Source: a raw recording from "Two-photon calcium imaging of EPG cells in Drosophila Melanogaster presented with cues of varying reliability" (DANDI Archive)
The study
The authors image EPG (head-direction, or compass) neurons in head-fixed Drosophila walking on an air-supported ball, and ask how the reliability of direction cues shapes the head-direction signal and how cues are combined and learned.

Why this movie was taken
One of many recordings with a closed-loop visual stripe (it moves with the fly's own turns) whose contrast changes every 200 s. Adult female, fly 8, 60D05/GCaMP7f; GCaMP7f brightens with calcium, a proxy for activity. The protocerebral bridge, a row of glomeruli in which each half maps the full circle of directions, runs across the frame. Top: fluorescence. Bottom: rise above each pixel's 20th percentile in this clip; leftover brain movement also shows there. Mean of 12 planes, so depth is lost; 3 volumes averaged per frame, about 0.33 s apart, 0 to 59.46 s. Motion-corrected in plane and smoothed; fixed contrast; may be rotated or mirrored; scale not recorded. Dim stripe until 19.8 s, then bright. Heading on the ball, sampled every 1.5 s: fluctuates within about 70 degrees until 39 s, turns about 290 degrees by 43.5 s, nearly constant to 54 s, then about 130 degrees further by 55.5 s and about 35 degrees back by 58.5 s.

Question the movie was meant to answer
Where along the bridge is there activity, and does its position, width or brightness change with the stripe's contrast or the fly's turns?

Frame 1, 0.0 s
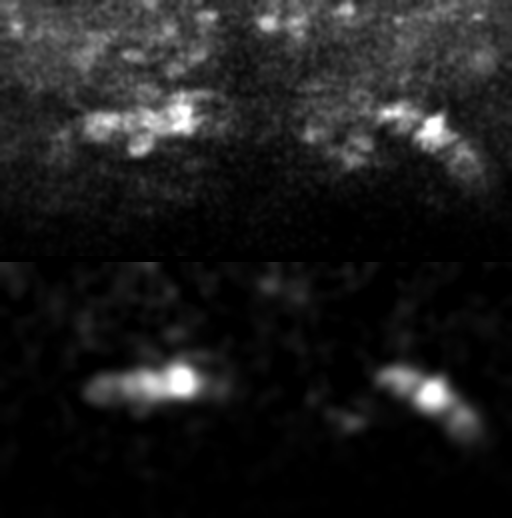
EPG neurons are the fly's compass cells: each takes input in one wedge of the ring-shaped ellipsoid body and sends an axon to one glomerulus of the protocerebral bridge. Other work shows that recurrent excitation and broad inhibition confine their activity to one bump on the ring. PEN neurons push this bump around as the fly turns, while inhibitory ring neurons carry visual cues that anchor it through plastic synapses. Because each half of the bridge maps the full circle, one heading should appear there as two bumps. The experiment asks whether a more visible stripe changes the bump's position, width or amplitude, and how well it follows turns.

The compass is already holding a heading estimate under the dim stripe. GCaMP7f calcium is high in one group of glomeruli per half, strongest near the midline end of one group and in the middle of the other, more lateral group, with weaker activity in neighbouring glomeruli. The peak lies toward the midline in one half but laterally in the other, as expected if the map repeats across the bridge rather than mirrors. Glomeruli between the groups are mostly quiet, probably reflecting inhibition. Scattered spots above the bridge, probably cell bodies or other processes, rise little over baseline. One frame cannot show whether the bump tracks heading.

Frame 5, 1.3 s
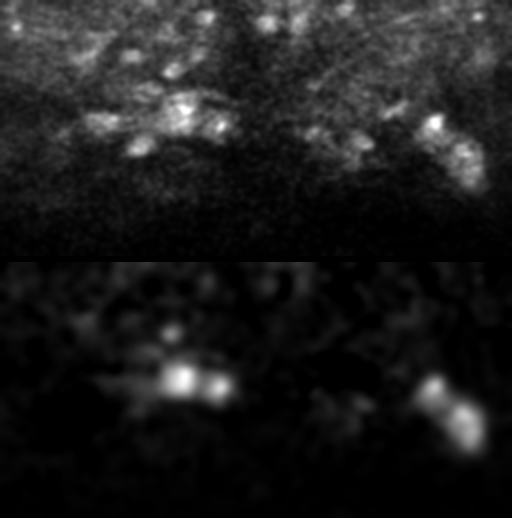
The compass is updating its heading estimate: both bumps slide in the same direction along the bridge, by roughly half to one glomerulus. In one half, EPG calcium falls in the lateral glomeruli and rises in the next glomerulus toward the midline. In the other, the medial glomerulus falls nearly silent while the outermost brightens until it rivals or exceeds the former peak. Most of the handover comes after 0.7 s. Matched movement, toward the midline on one side and away from it on the other, strengthens the reading of two copies of one repeated map.

A turn is the likely cause, because the bumps move about 30 degrees while the fly is recorded turning 47 degrees by 1.5 s. PEN neurons would excite EPG cells ahead of the bump while inhibition silences those behind. The former peaks dim as activity is shared between neighbours, and GCaMP7f decay probably prolongs the trailing signal.

A cell-body-like spot just above the first bump roughly doubles in brightness while its neighbours change much less. It is probably an EPG cell body tuned to this heading, showing its own calcium.

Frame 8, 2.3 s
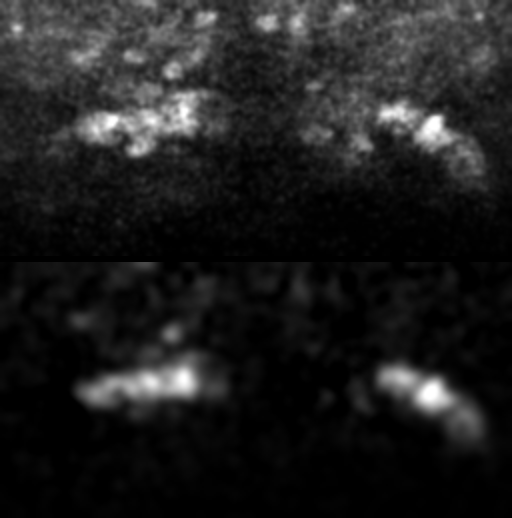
The compass reverses its last update: both bumps now slide back along the bridge, away from the midline in one half and toward it in the other. The change begins weakly, then most of the handover comes after 2.0 s. In the first half, EPG calcium fades in the glomerulus nearest the midline and rises across the more lateral ones. In the other, the outermost glomerulus dims, its medial neighbour takes over as the peak, and the next one inward switches on. This matched reversal supports a shared drive from the ring rather than separate changes in each half.

The bumps have already moved by about 40 degrees, yet the heading record shows the fly turning back only 14 degrees between 1.5 and 3.0 s. A small turn can therefore explain only part of this, and the rest is probably drift of the compass under a weak visual anchor. A brief turn between samples is the alternative. Each bump looks broader, probably because averaging over 0.33 s and slow GCaMP7f decay blend old and new positions, so a less certain heading estimate need not be invoked.

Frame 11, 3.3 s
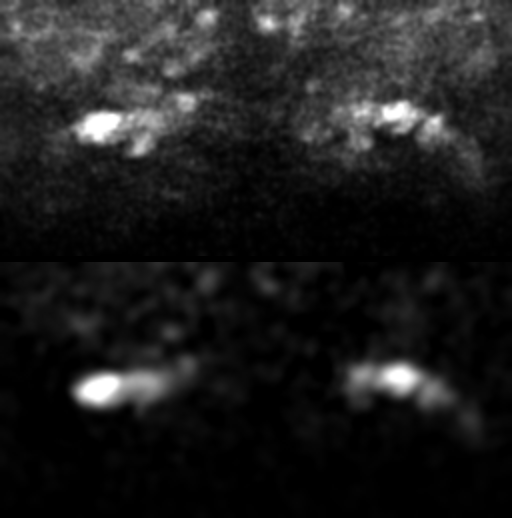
The compass keeps sliding in the direction it took after its last reversal, and the bumps appear to pass the positions they held at the start. In one half, EPG calcium drains from the medial glomeruli while the most lateral active glomerulus takes over by 2.6 s and keeps brightening. In the other half, the peak passes one glomerulus toward the midline, the next inward switches on, and the outermost fades.

Between 1.5 and 3.0 s the bumps travel about 70 degrees while recorded heading changes by 14 degrees, so the compass has slipped relative to the fly's true heading. A brief unsampled turn could push the bump this far but would not leave it there. Drift of the ring under a dim, weakly anchoring stripe is the likelier cause; in other work the bump drifts similarly when flies walk in darkness (PMC12724720).

On the side where the peak moved laterally, activity condenses from a plateau into a strong peak, supporting the idea that the earlier breadth was partly a transition. The other half sharpens less, so uneven GCaMP7f expression or EPG sampling between glomeruli may contribute. The stripe is still dim, so a contrast change cannot explain this brightening.

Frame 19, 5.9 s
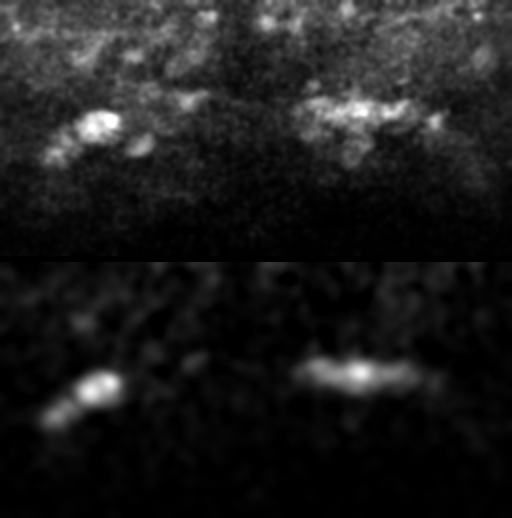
The compass reverses twice, ending farther along than at any earlier point. Until 4.2 s both bumps swing back: EPG calcium spreads toward the midline in one half, while the lateral neighbour catches up with or passes the peak in the other. By 4.6 s they have turned around again, with the largest step between 4.9 and 5.6 s. In the first half, medial glomeruli fall quiet and a previously silent, more lateral one switches on beside the persisting peak; in the other, the peak moves one glomerulus toward the midline.

This probably reflects small turns in alternating directions, with drive shifting between opposing PEN populations, although drift under the dim stripe remains possible. Calcium in the second half is now dimmer and spread over about three glomeruli, while the first half holds about two. That asymmetry argues against reading heading certainty from one half's width; a moving bump, slow decay and uneven sampling probably contribute. The stripe's contrast has not changed.

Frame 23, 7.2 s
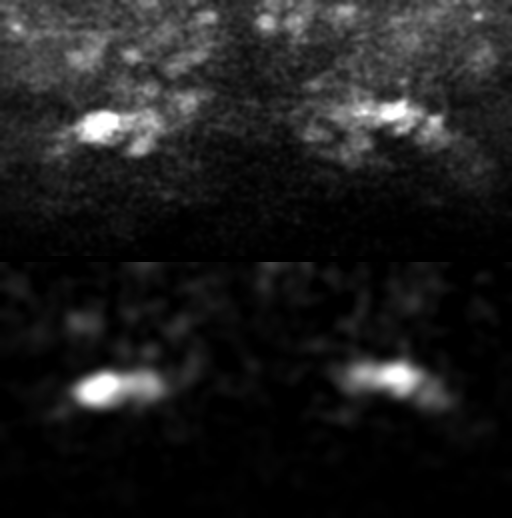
The compass reverses again. The outward swing lasts only to about 6.2 s, when EPG calcium edges further into the most lateral active glomerulus of one half and the most medial of the other. Both bumps then move back together by about one glomerulus, mostly between 6.2 and 6.9 s. In the first half the peak stays in the same glomerulus while its lateral neighbour falls nearly silent and its medial neighbour switches on. In the other, the medial flank drains and the peak passes one glomerulus laterally. A turn back, driven through the opposing PEN population, is the likely cause, though drift remains possible.

Both bumps end brighter, and the second has condensed from a plateau into a clear peak. Its breadth had persisted while the bump barely moved, so motion blur alone does not explain it. Uneven sampling or a truly weaker bump could contribute. In other work bump amplitude rises with turning speed, which may also help here; the stripe is still dim.

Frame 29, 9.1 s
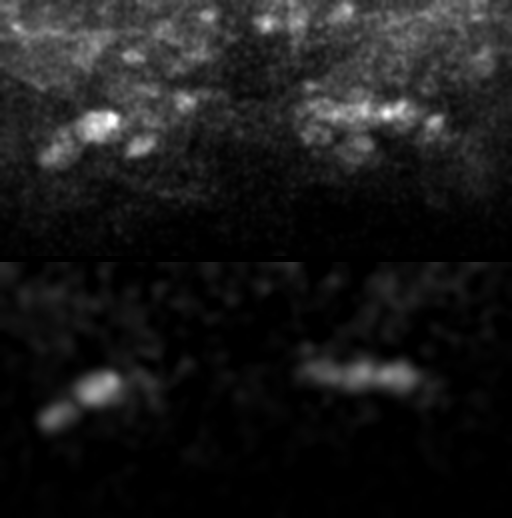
The compass drifts and loses strength while the fly holds its heading: both bumps shift about half to one glomerulus back toward the configuration seen near 5.9 s, while EPG calcium falls by about half in both halves. The shift is gradual. In the first half the lateral neighbour switches on from 7.5 s and the medial flank is almost silent by 9.1 s, although the peak stays in the same glomerulus. In the other half the outermost active glomerulus fades and one nearer the midline joins, leaving a dim plateau over about three.

Recorded heading changes by only 2 degrees between 7.5 and 9.0 s, so most of this slow slide is drift under the dim stripe rather than a turn. The dimming comes mainly after 7.8 s and is shared by both halves, so the ring's overall activity has probably weakened because the fly stopped turning, and perhaps walking. In other work bump amplitude varies with turning speed (PMC5440168). Cell-body-like spots above the bridge hold their brightness, so a shift in imaging depth is unlikely. The two-versus-three-glomerulus asymmetry returns at a similar bump position, favouring uneven sampling between glomeruli over a change in heading certainty.

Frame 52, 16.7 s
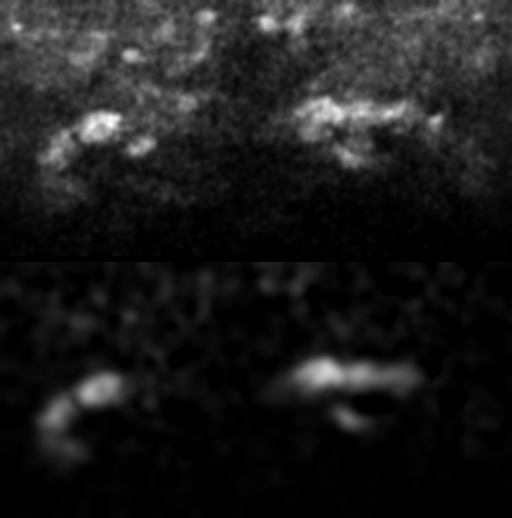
The compass first weakens, then recovers and swings back and forth. EPG calcium is lowest around 10.1 to 11.1 s in both halves, though the bumps survive, and has clearly recovered by 13.1 s. By 14.0 s activity moves laterally in the first half and medially in the other. It has reversed by 15.0 s and returned by 16.7 s, when a faint third glomerulus lateral to the earlier pair is active, as it was at 14.0 s, and the second half peaks at its most medial bright glomerulus.

Recorded heading stays within 2 degrees from 9.0 to 13.5 s, so the dimming fits a fly that is not turning, and the bumps' wander of roughly 30 degrees meanwhile is drift. The fly then turns 28 degrees one way by 15.0 s and 35 degrees back by 16.5 s, and the bumps follow both turns, probably through opposing PEN populations. At the same recorded heading the bumps now lie nearly two glomeruli from where they were at 3.0 s, so the compass has slipped steadily under the dim stripe.

The recovery precedes the stripe's brightening, so contrast cannot explain it; forward walking might. A patch below the second half brightens with its medial activity, probably a folded part of those glomeruli or their EPG neurites flattened by plane averaging. With the first bump now also spanning about three glomeruli, the earlier two-versus-three asymmetry is not fixed, so uneven sampling alone cannot explain it.

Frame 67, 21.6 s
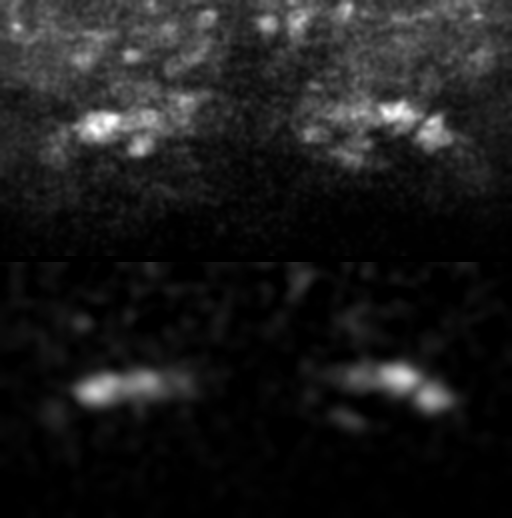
The compass swings between two positions, then jumps most of the way back as the stripe brightens, without a matching turn. Both bumps sit inward along the first half and laterally along the second at 17.0 to 17.3 s, move out again by 18.3 s, and stay there until about 19.3 s. From 19.6 s they move inward: by 19.9 s the first half's lateral glomeruli have faded and a more lateral glomerulus of the second half has switched on. After a partial return by 20.6 s, the bumps make a larger step: by 21.6 s medial neighbours join the first half's peak, and the second half peaks laterally.

The bumps have moved roughly 65 degrees since 19.3 s, whereas recorded heading changes 24 degrees between 19.5 and 21.0 s, in the direction that should have carried them outward. Turning alone therefore does not explain the shift. The 19.9 s step began about as the stripe brightened, leaving almost no time for a visual response and GCaMP7f's rise, so drift or a brief turn may have started it. The later step is probably ring-neuron input pulling the bump back toward the clearer stripe; in other work plastic visual synapses hold the bump at a stored offset from the cue (PMC12724720). The second bump ends stronger and more condensed, but not clearly beyond its range under the dim stripe, so a contrast effect on amplitude or width is not yet evident.

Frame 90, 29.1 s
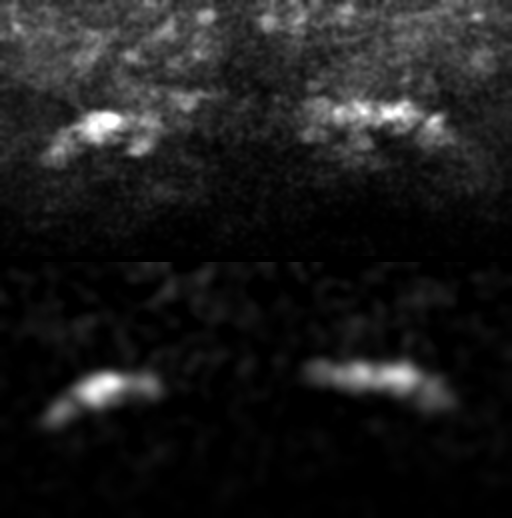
The compass holds one heading for several seconds, briefly losing strength, then follows small turns back and forth. By 22.9 s EPG calcium has shifted slightly laterally in the first half and medially in the second. The peaks hold there through 26.5 s, although both bumps dim sharply at 25.5 s. Because activity recovers in the same place, the heading estimate survived, through persistent recurrent excitation or renewed visual input. Heading barely changes from 24.0 to 25.5 s and spots above the bridge keep their brightness, so the dip probably reflects a pause in movement rather than a depth shift.

From 26.8 s the bumps step inward by about half a glomerulus and back several times, reaching inward again at 27.8 and 28.7 s. By 29.1 s they reverse, recruiting a more lateral glomerulus in the first half and more medial ones in the second. The slower of these moves match the recorded turns of about 20 degrees each way, as expected if the bump is now tied to heading. Unlike under the dim stripe, the bumps have kept a nearly constant relation to recorded heading since 22.5 s, probably because the clearer stripe anchors them.

The second bump now spans about four glomeruli, probably because residual GCaMP7f signal trails a fast turn. The bright stripe has therefore not consistently narrowed or strengthened the bumps.

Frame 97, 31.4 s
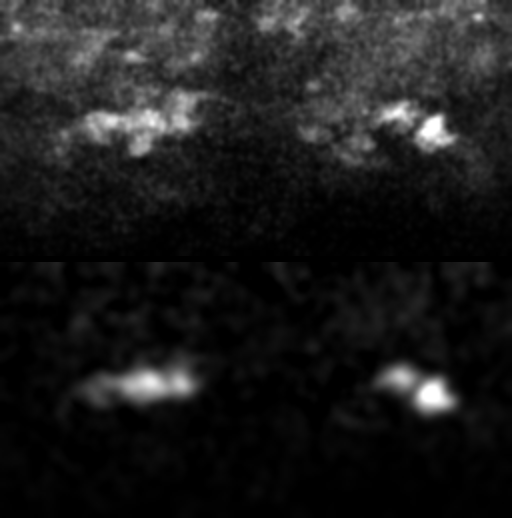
The compass finishes its outward swing, pauses, then rotates back past the midrange. By 29.4 s EPG calcium peaks in the most lateral active glomerulus of the first half and the most medial of the second, where it holds and dims until 30.1 s. Both bumps have reversed by 30.7 s. The largest step follows by 31.0 s, and by 31.4 s activity reaches near the midline in the first half and peaks far laterally in the second, roughly two glomeruli in 1.3 s.

A turn driven through PEN neurons is the likely cause: heading moves 25 degrees one way by 30.0 s and 46 degrees back by 31.5 s, in step with the bumps. Strengthening during the rotation fits speed-dependent drive.

The first bump now spans about three glomeruli and the second two, reversing the earlier asymmetry. Width thus partly follows position along each half, probably through sampling or anatomy rather than heading certainty. The patch below the second half brightens with that half's most medial active glomerulus from 29.4 s and fades as the bump leaves, supporting a folded part of the same arbor.

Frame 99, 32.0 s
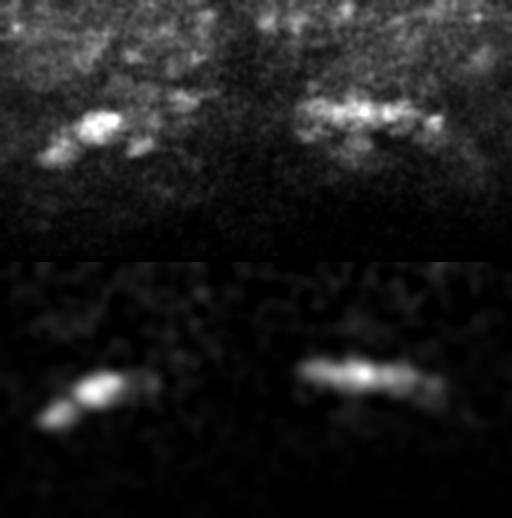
The compass reverses sharply, and both bumps rotate outward along the first half and toward the midline along the second, by roughly one and a half to two glomeruli in 0.65 s. By 31.7 s EPG calcium in the first half has shifted to a more lateral peak, and the second half's former outermost peak shares activity with its medial neighbours. By 32.0 s the first half's medial glomeruli are nearly silent and a glomerulus lateral to the peak is strongly active, while the second half's activity reaches almost to the midline.

A fast turn back, driven through the opposing PEN population, is the likely cause, although brief turns like this can escape the heading record. The first bump condenses to two glomeruli as the second spreads over about four, again linking width to position. Slow GCaMP7f decay probably explains the second bump's faint outer tail, but not the newly active glomeruli ahead of its peak, where real spread or movement within the averaged frame must contribute.

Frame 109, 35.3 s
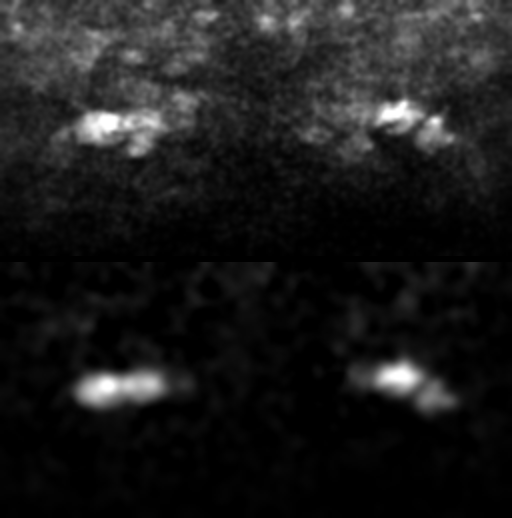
The compass swings back toward its midrange and then makes smaller alternating corrections. By 32.7 s both bumps have rotated about half to one glomerulus: EPG calcium drains from the most lateral active glomerulus of the first half and its medial neighbour switches on, while the second half's peak moves laterally. A slower outward drift follows until 33.7 s. Both bumps then step back by 34.3 s, nearly hold, and move further by 35.3 s, when two neighbouring glomeruli share the first peak and a more lateral glomerulus rejoins the second. Shifts of this size fit small alternating turns within the recorded heading range, driven through opposing PEN populations. At the sampled times the bumps keep the same relation to heading as in the preceding ten seconds, so the compass still tracks the fly under the bright stripe.

The second bump, spread over four glomeruli at 32.0 s, stays condensed to about two at 33.7 s, though nearly as far outward. Rapid movement therefore probably added to its earlier breadth, alongside position. The stripe has stayed bright, so contrast explains neither the broadening nor the narrowing.

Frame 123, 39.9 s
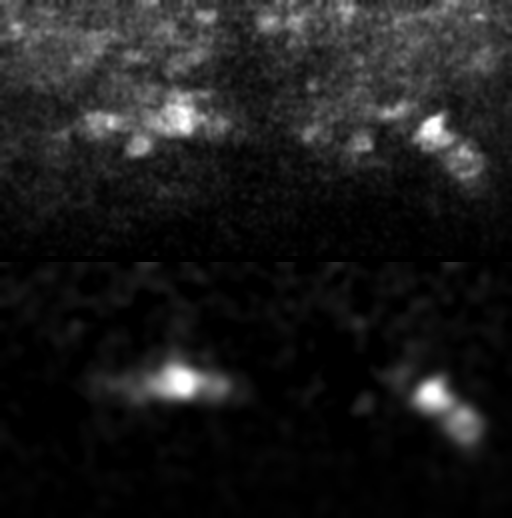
The compass makes one quick swing and returns, holds a heading for about two seconds, then rotates fast as the fly begins its large recorded turn. At 36.3 s both bumps jump inward by about half to one glomerulus: the first half's peak passes to its medial neighbour and a lateral glomerulus lights up strongly in the second. They are back by 36.9 s, as expected from a brief turn and return. Both EPG bumps then stay put but lose strength, dimmest around 38.2 to 38.6 s, while recorded heading is constant and the fly is probably pausing. They recover by 38.9 s, just before moving. At 39.2 s the first half starts recruiting medial neighbours. By 39.9 s its peak has jumped about two glomeruli toward the midline, leaving a faint trail, while the second half's peak has moved about one glomerulus laterally and another beyond it has switched on.

Because heading stays within its usual range until 39 s and then turns about 290 degrees by 43.5 s, this rotation is well tied to a turn, probably through sustained drive from one PEN population. Both bumps strengthen just before and as they move, consistent with movement-linked drive under an unchanged bright stripe.

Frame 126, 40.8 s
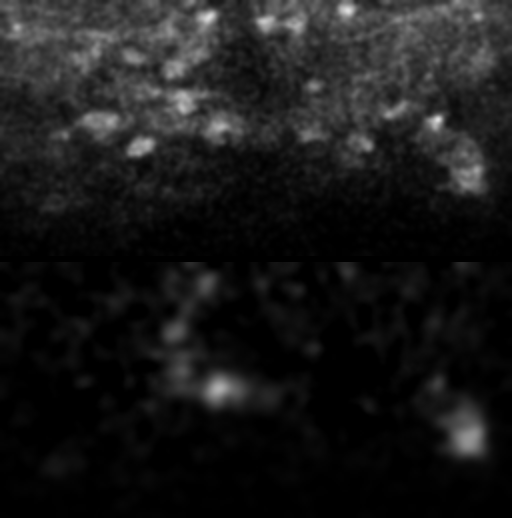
The compass keeps rotating in the same direction, passing about one more glomerulus in each half as the recorded large turn continues. In the second half, EPG calcium has shifted to the lateral neighbour by 40.2 s; in the first, the medial neighbour takes over by 40.5 s. The former peaks fade behind them. By 40.8 s, faint activity appears still nearer the midline in the first half, and the second peak sits at the far end of its lateral glomerulus. Since 39.2 s the bumps have advanced at about 70 degrees per second, close to the recorded turning speed of about 78 degrees per second, as expected under sustained PEN drive.

Both bumps dim while moving, so the strengthening I linked to movement does not hold throughout this turn. These glomeruli may simply be sampled or labelled more weakly.

A column of activity and a few cell-body-like spots brighten above the first bump, while other spots beside them do not change, which argues against a shift in imaging depth. One of these spots also brightened at 1.3 to 2.0 s, when the bumps occupied much the same glomeruli. They are probably EPG cell bodies and neurites carrying the same heading tuning as their bridge arbors.

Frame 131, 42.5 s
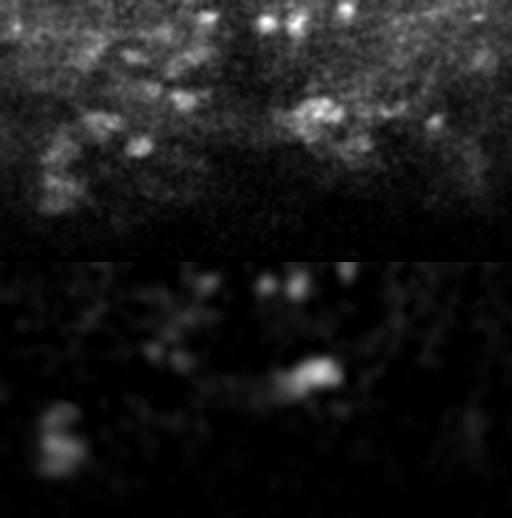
The compass carries its heading estimate across the ends of the map as the recorded large turn continues in the same direction. At 41.2 s, while EPG calcium in the second half is still strong in the outermost glomerulus, the most lateral glomerulus of the first half switches on; by 41.8 s the second half's lateral activity has nearly gone. The first half's medial bump spreads across the midline and by 42.5 s is strongest in the second half's medial glomeruli. The new lateral bump has also recruited a neighbour on its medial side.

This wraparound is what one bump circling the ellipsoid body should produce, because adjacent wedges of the ring project to opposite ends of each half-bridge. The three active sites around 41.5 s therefore need not mean three heading estimates. The bumps are dim during the crossing and recover by 42.5 s, probably because activity is split across the map's ends, with uneven sampling contributing.

Cell-body-like spots near the midline brighten between about 41 and 42 s and then begin to fade, while other spots in the same plane of view stay unchanged. This selective, transient rise is probably somatic calcium in EPG cells tuned to the headings being passed, not a depth shift.

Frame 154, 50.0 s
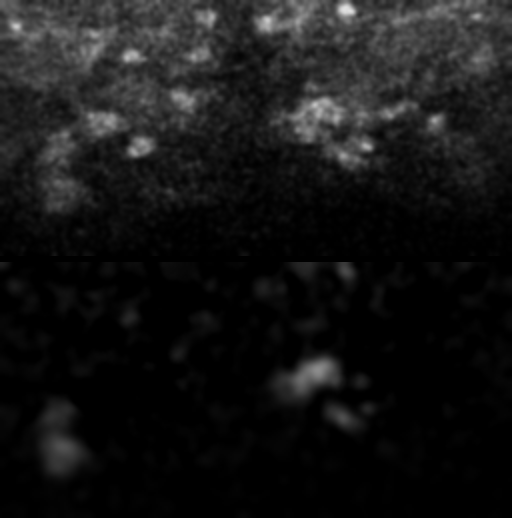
The compass stops rotating and holds one heading after the large recorded turn ends at about 43.5 s. By 45.1 s the last of the movement has shifted EPG calcium in the first half from its most lateral glomerulus to the medial neighbour, while the second half stays active near the midline. Because a 290-degree turn falls about 70 degrees short of a full circle, this resting place toward the outward side of the earlier range fits a bump that tracked the turn. The last 20 degrees or so of movement come after heading has become constant, partly because slow GCaMP7f decay lets the old position linger.

Heading is then constant to within about a degree, yet by 48.7 to 50.0 s the first half's peak slips back to the lateral glomerulus and the second half's activity spreads slightly toward the midline. This matched shift of about 20 degrees is therefore not a turn; slow drift of the ring or correction by the bright stripe could cause it. Both bumps are weaker than during the turn's end, dimmest at 48.7 s, as expected for a fly that is not turning, although walking is unrecorded here.

The patch below the second half becomes active by 45.1 s and persists with the medial bump, favouring EPG processes of the bridge, perhaps a neighbouring glomerulus.

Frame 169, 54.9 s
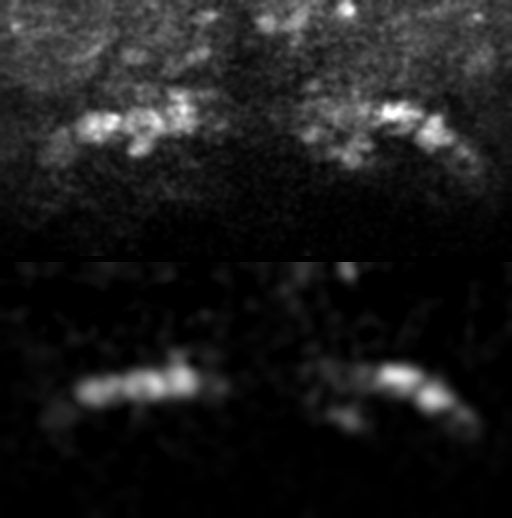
The compass holds one heading for about four seconds, then rotates abruptly as the fly begins its next recorded turn. Through 54.2 s both EPG bumps stay weak and nearly fixed, with recorded heading almost constant. The small outward shift noted by 50.0 s partly reverses, so it was probably minor drift around a stable estimate maintained by recurrent excitation and the bright stripe.

By 54.9 s calcium has jumped two to three glomeruli, medially in the first half and laterally in the second, leaving only faint traces at the old sites. The direction matches the earlier large turn, and the size suits the roughly 130-degree turn recorded by 55.5 s, probably driven by the same PEN population.

Both bumps brighten strongly as they move under an unchanged stripe, supporting movement-linked drive rather than contrast. Three first-half glomeruli are now almost equally active, probably because the fast-moving bump is blended within the averaged frame and by slow GCaMP7f decay.

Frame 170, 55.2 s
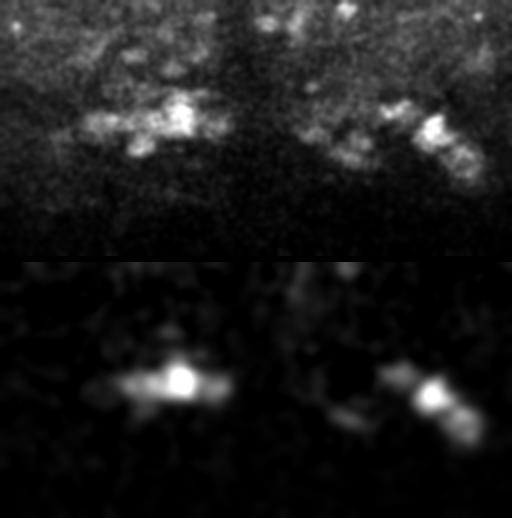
The compass keeps rotating the same way as the recorded turn nears its end, and its activity condenses. In 0.33 s both EPG bumps advance another half to one glomerulus. In the first half, calcium drops back in the lateral glomerulus, the medial one becomes a single strong peak, and the next toward the midline switches on. In the second half, the former peak fades, its lateral neighbour takes over, and the outermost glomerulus brightens. The total shift is now about three glomeruli, close to the roughly 130 degrees recorded by 55.5 s, as expected if PEN drive carried the bump through most of the turn.

The first half's plateau has resolved into one peak with weaker flanks, supporting blending during fast movement as the cause of its earlier breadth. Both peaks strengthen together, in raw fluorescence too, so a low baseline in rarely used glomeruli does not explain it. Movement-linked drive probably does, since the stripe is unchanged.

